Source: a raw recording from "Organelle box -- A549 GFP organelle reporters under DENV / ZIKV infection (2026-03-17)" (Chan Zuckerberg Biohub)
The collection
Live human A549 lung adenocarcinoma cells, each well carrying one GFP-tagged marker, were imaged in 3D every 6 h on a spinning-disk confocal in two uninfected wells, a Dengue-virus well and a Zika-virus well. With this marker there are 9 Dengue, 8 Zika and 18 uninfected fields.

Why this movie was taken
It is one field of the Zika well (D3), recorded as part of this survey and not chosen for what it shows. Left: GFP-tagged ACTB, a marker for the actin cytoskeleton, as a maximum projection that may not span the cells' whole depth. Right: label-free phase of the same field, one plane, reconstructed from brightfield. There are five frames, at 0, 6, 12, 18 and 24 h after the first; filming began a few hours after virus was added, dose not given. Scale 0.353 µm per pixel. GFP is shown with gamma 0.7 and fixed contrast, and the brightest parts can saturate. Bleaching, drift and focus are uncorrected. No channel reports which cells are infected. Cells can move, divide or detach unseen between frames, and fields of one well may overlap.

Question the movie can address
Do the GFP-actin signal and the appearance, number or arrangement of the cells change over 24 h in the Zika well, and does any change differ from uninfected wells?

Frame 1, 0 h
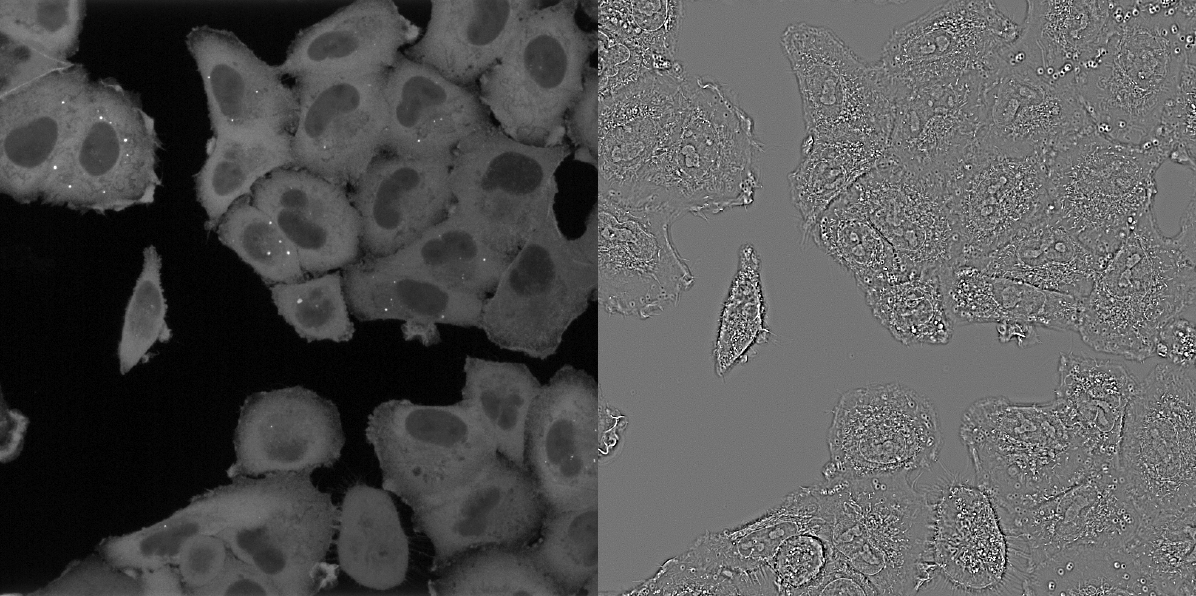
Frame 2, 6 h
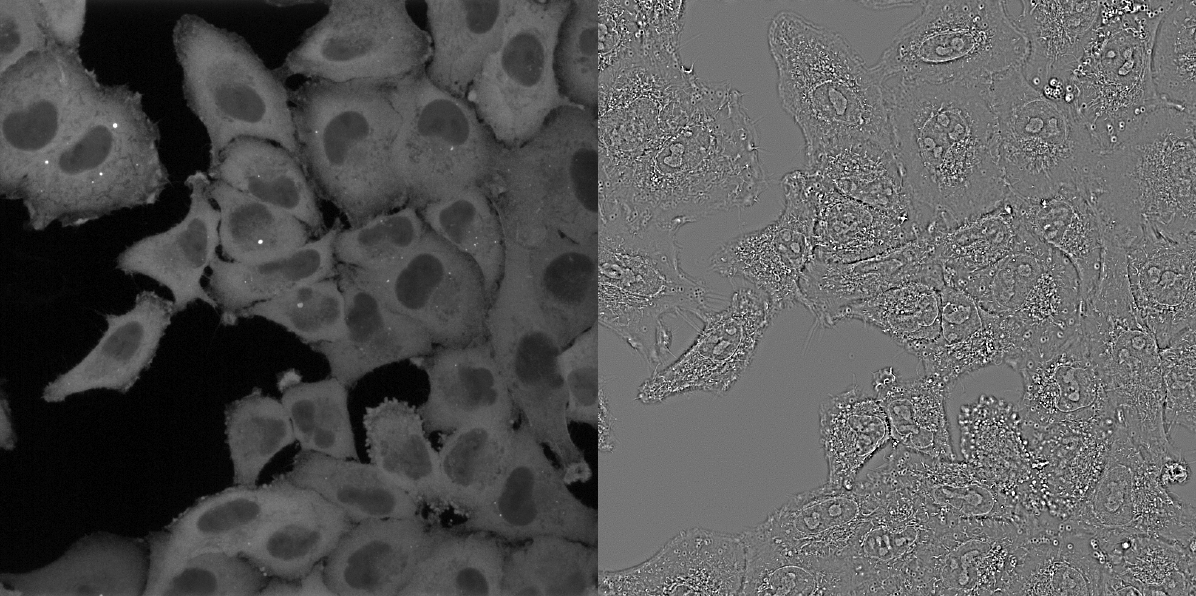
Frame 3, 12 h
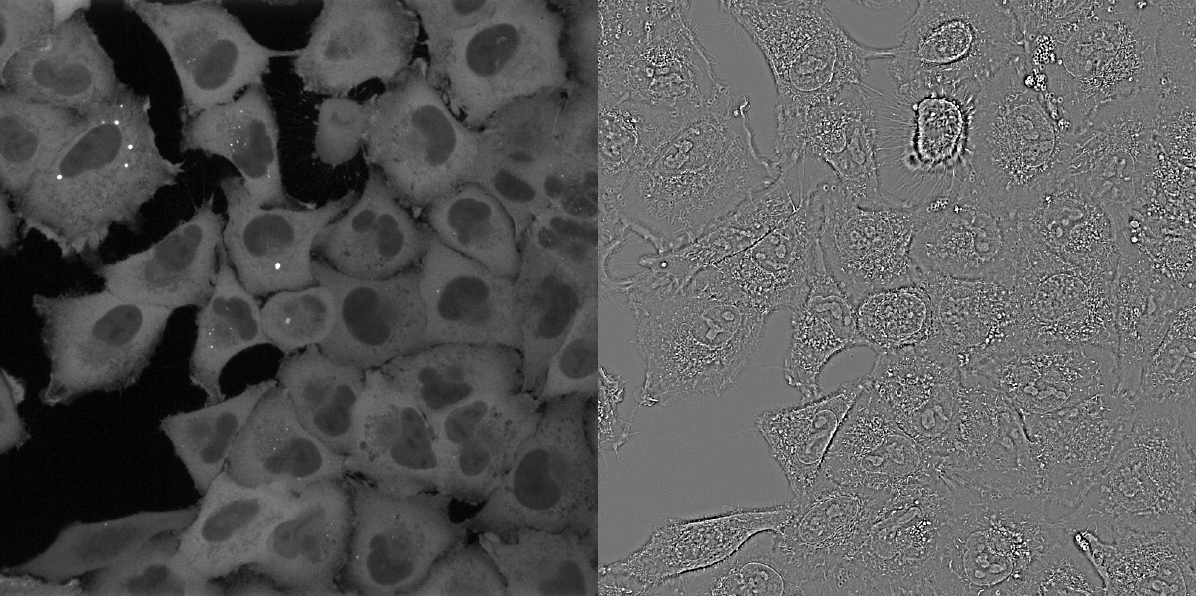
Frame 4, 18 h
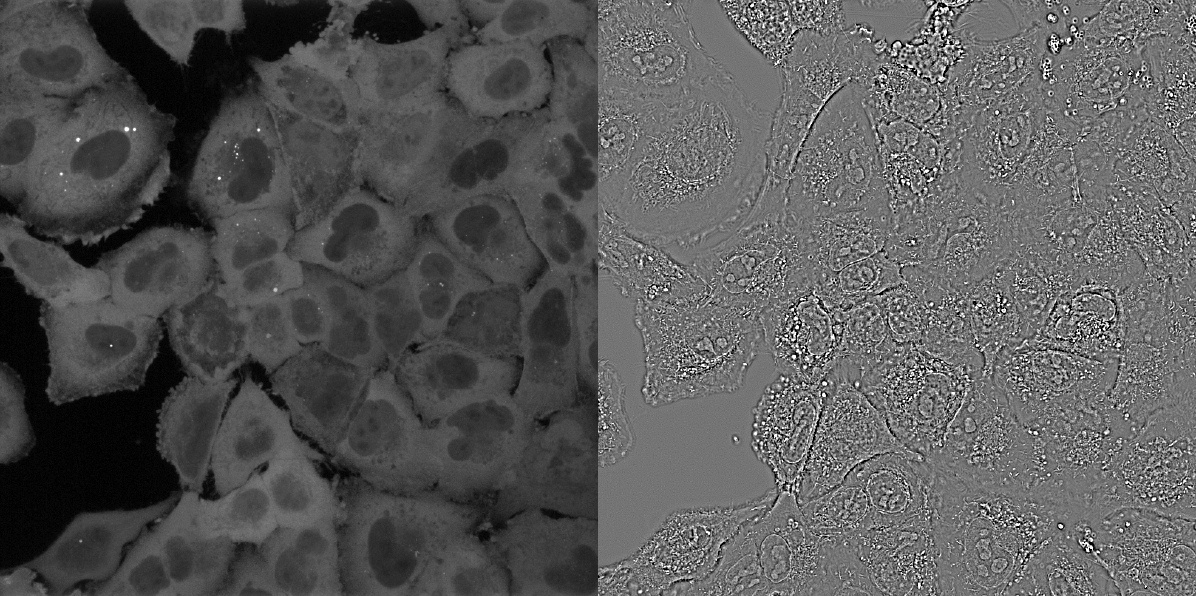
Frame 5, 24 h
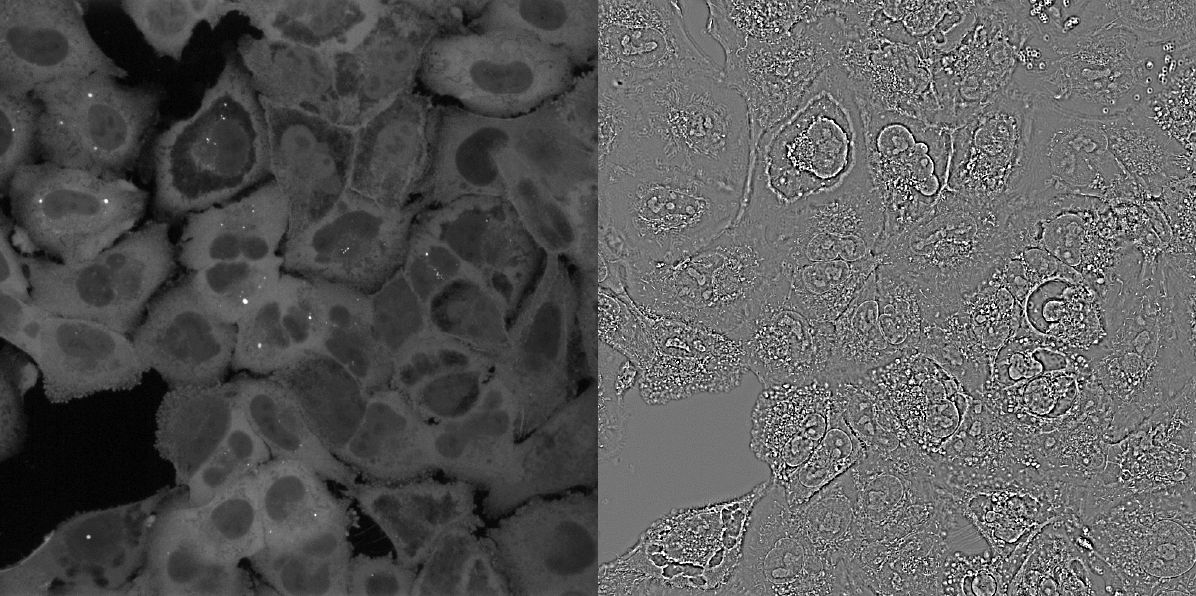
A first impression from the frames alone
A ring vacuole splits one cell into an actin-rich shell and an inner island of nucleus, juxtanuclear patch and puncta. At 18 h this cell has even cytoplasm and an indented nucleus with puncta clustered in the indentation. At 24 h a wide GFP-ACTB-poor ring surrounds the nucleus and the juxtanuclear patch together, and the puncta are still in the patch. The outer cytoplasm and edge keep their shape. The swelling compartment therefore seems to lie outside the nucleus plus its probable centrosome/Golgi zone. Simple nuclear-envelope ballooning would be expected to separate the patch from the nucleus. Peripheral or perinuclear ER sheets swelling and fusing around a tethered centre is a possible explanation (inference). How the inner island stays centred is unexplained.

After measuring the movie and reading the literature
Clear ring isolates nucleus in one Zika-well cell
Between two frames six hours apart, one cell in the Zika-exposed well gained a clear ring that separates a central island, made of the nucleus and neighbouring granular organelles, from an outer shell of cytoplasm; whether the ring is a closed fluid compartment is untested.

What could not be tested comes first. No z-stack, ER, nuclear-envelope or viral marker, or frame between 18 and 24 h was available, so a closed lumen, its membrane, fusion of vacuoles and infection of this cell are all untested.

What is seen is one cell. At 18 h its cytoplasm is even and its nucleus kidney-shaped, with puncta in the hollow. At 24 h a GFP-poor ring of about 500 µm² and 6 µm width surrounds an island of rounder nucleus and granular patch. Ring signal is about 0.3 of the shell, and phase shows sharp contours at both edges. A complete ring was found in 1 cell across 6 movies. Strict continuity is not proven: the segmentation was open at the narrow right side.

Two parts of the first report fail. Puncta are not all in the patch, and the shell is dimmer than the earlier cytoplasm, not actin-rich.

The ring lies outside nucleus and patch together. A thin GFP rim seems to separate it from the nucleus, though the alignment used can exaggerate a rim and had no control; one Dengue cell shows such a rim without alignment. This speaks against simple nuclear-envelope ballooning. Stress-induced swelling of that space is published at up to about 120 nm.

Of about 16 vacuolated crops from infected fields, about 6 have vacuoles about halfway or more round the island; the rest are one-sided or scattered (hand-picked). Vacuolation was clear in 2 of 3 other infected movies, doubtful in ZIKV_8, and not seen in 2 uninfected. A preferred collar site is therefore only a hypothesis.

Measurements against a lumen: the ring is brighter in GFP than discrete Dengue vacuoles (49-66 against 26-34), its phase is more granular (SD 30-50 against 14-35), and a punctum lies in it. The neighbours' dark zones are shallow. My automatic detector did not separate infected from uninfected fields.

Projection: a maximum projection cannot easily invent a dark ring, because any bright plane would fill it, but if it misses part of the depth, thin cytoplasm above or below may be lost, making thinned cytoplasm look like a lumen. The single phase plane confirms the contours, not closure. Six-hour sampling hides how the ring formed.

I favour an extreme form of known flavivirus vacuolation (about 55%) over thinned cytoplasm (about 28%). The nearest opened paper is the review PMC6971992; the primary paper it cites could not be opened and may already show such rings. What is left as new is the geometry, in one cell.

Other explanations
1. Thinned or collapsed cytoplasm around a contracted nucleus-organelle mass, no closed lumen: about 28%. For: residual GFP, granules and punctum in ring, rounder nucleus; the neighbours' dark zones are shallow (95-145 against island 144-177) and may be this. Against: thick shell with sharp inner edge; closed vacuoles in Dengue cells. 2. Nuclear-envelope ballooning: about 10%. For: ring follows the bare side of the nucleus. Against: the patch stays with the nucleus; GFP rim, with the alignment caveat. 3. Cell-in-cell: about 4%. For: island resembles a round cell. Against: one nucleus at 18 h and no second one in the shell at 24 h. 4. Imaging or culture stress without virus: about 3%. Against: not seen in 2 uninfected fields; but wells are unreplicated.

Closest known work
Nearest opened: PMC6971992 (passages), a review stating that ZIKV causes extensive ER-derived vacuoles and paraptosis-like death; same effect, but no ring geometry in the passages read. It cites Monel 2017 EMBO J (PMC5470047), the key primary paper, which could not be opened; its images may already show rings. PMC7508361 (passages): ZIKV myoblasts, strong vacuolation and nuclear changes at 48 h; no ring described there. PMC9555206 (passages): 217 of 247 ZIKV-infected neural progenitors vacuolated; no ring described there. PMC10754076 (passages): flaviviruses gather ER into a perinuclear replication compartment, a possible reason for a central island; 'vacuol' and 'A549' not matched in its text. PMC10264389 (passages): ER stress widens the nuclear envelope space to at most about 120 nm, against micrometres here. PMC7917763 (passages): light-dependent vacuole at one side of the nucleus after plant extract; not a ring. PMC10766649 (search abstract only): SUN2 and cytoskeleton in flavivirus replication. Left as new: the ring around nucleus plus patch, in one cell.

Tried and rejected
Automatic GFP dark-hole detector: failed, since it marked clefts and nuclei and only part of the visible ring. Its area from 0 to 24 h was ZIKV_6 3.08 to 4.23, ZIKV_8 2.12 to 2.12, ZIKV_2 2.73 to 2.64, DENV_6 1.90 to 2.65, uninfected 1.15 to 1.45 and 1.99 to 1.74%, so it does not separate infected from uninfected. High-contrast phase pixels from 0 to 24 h: infected 7.6 to 13.1, 10.0 to 14.8, 10.2 to 11.7, DENV 9.2 to 11.4%; uninfected 9.4 to 9.0 and 8.4 to 7.6%; but ZIKV_2 also fell to 5.0% at 6 h, and debris and round cells count too, so this is weak. Phase drift registration gave nonsense. Threshold segmentation was open at the right. Radial tracing strayed into the gap or neighbour in some sectors.

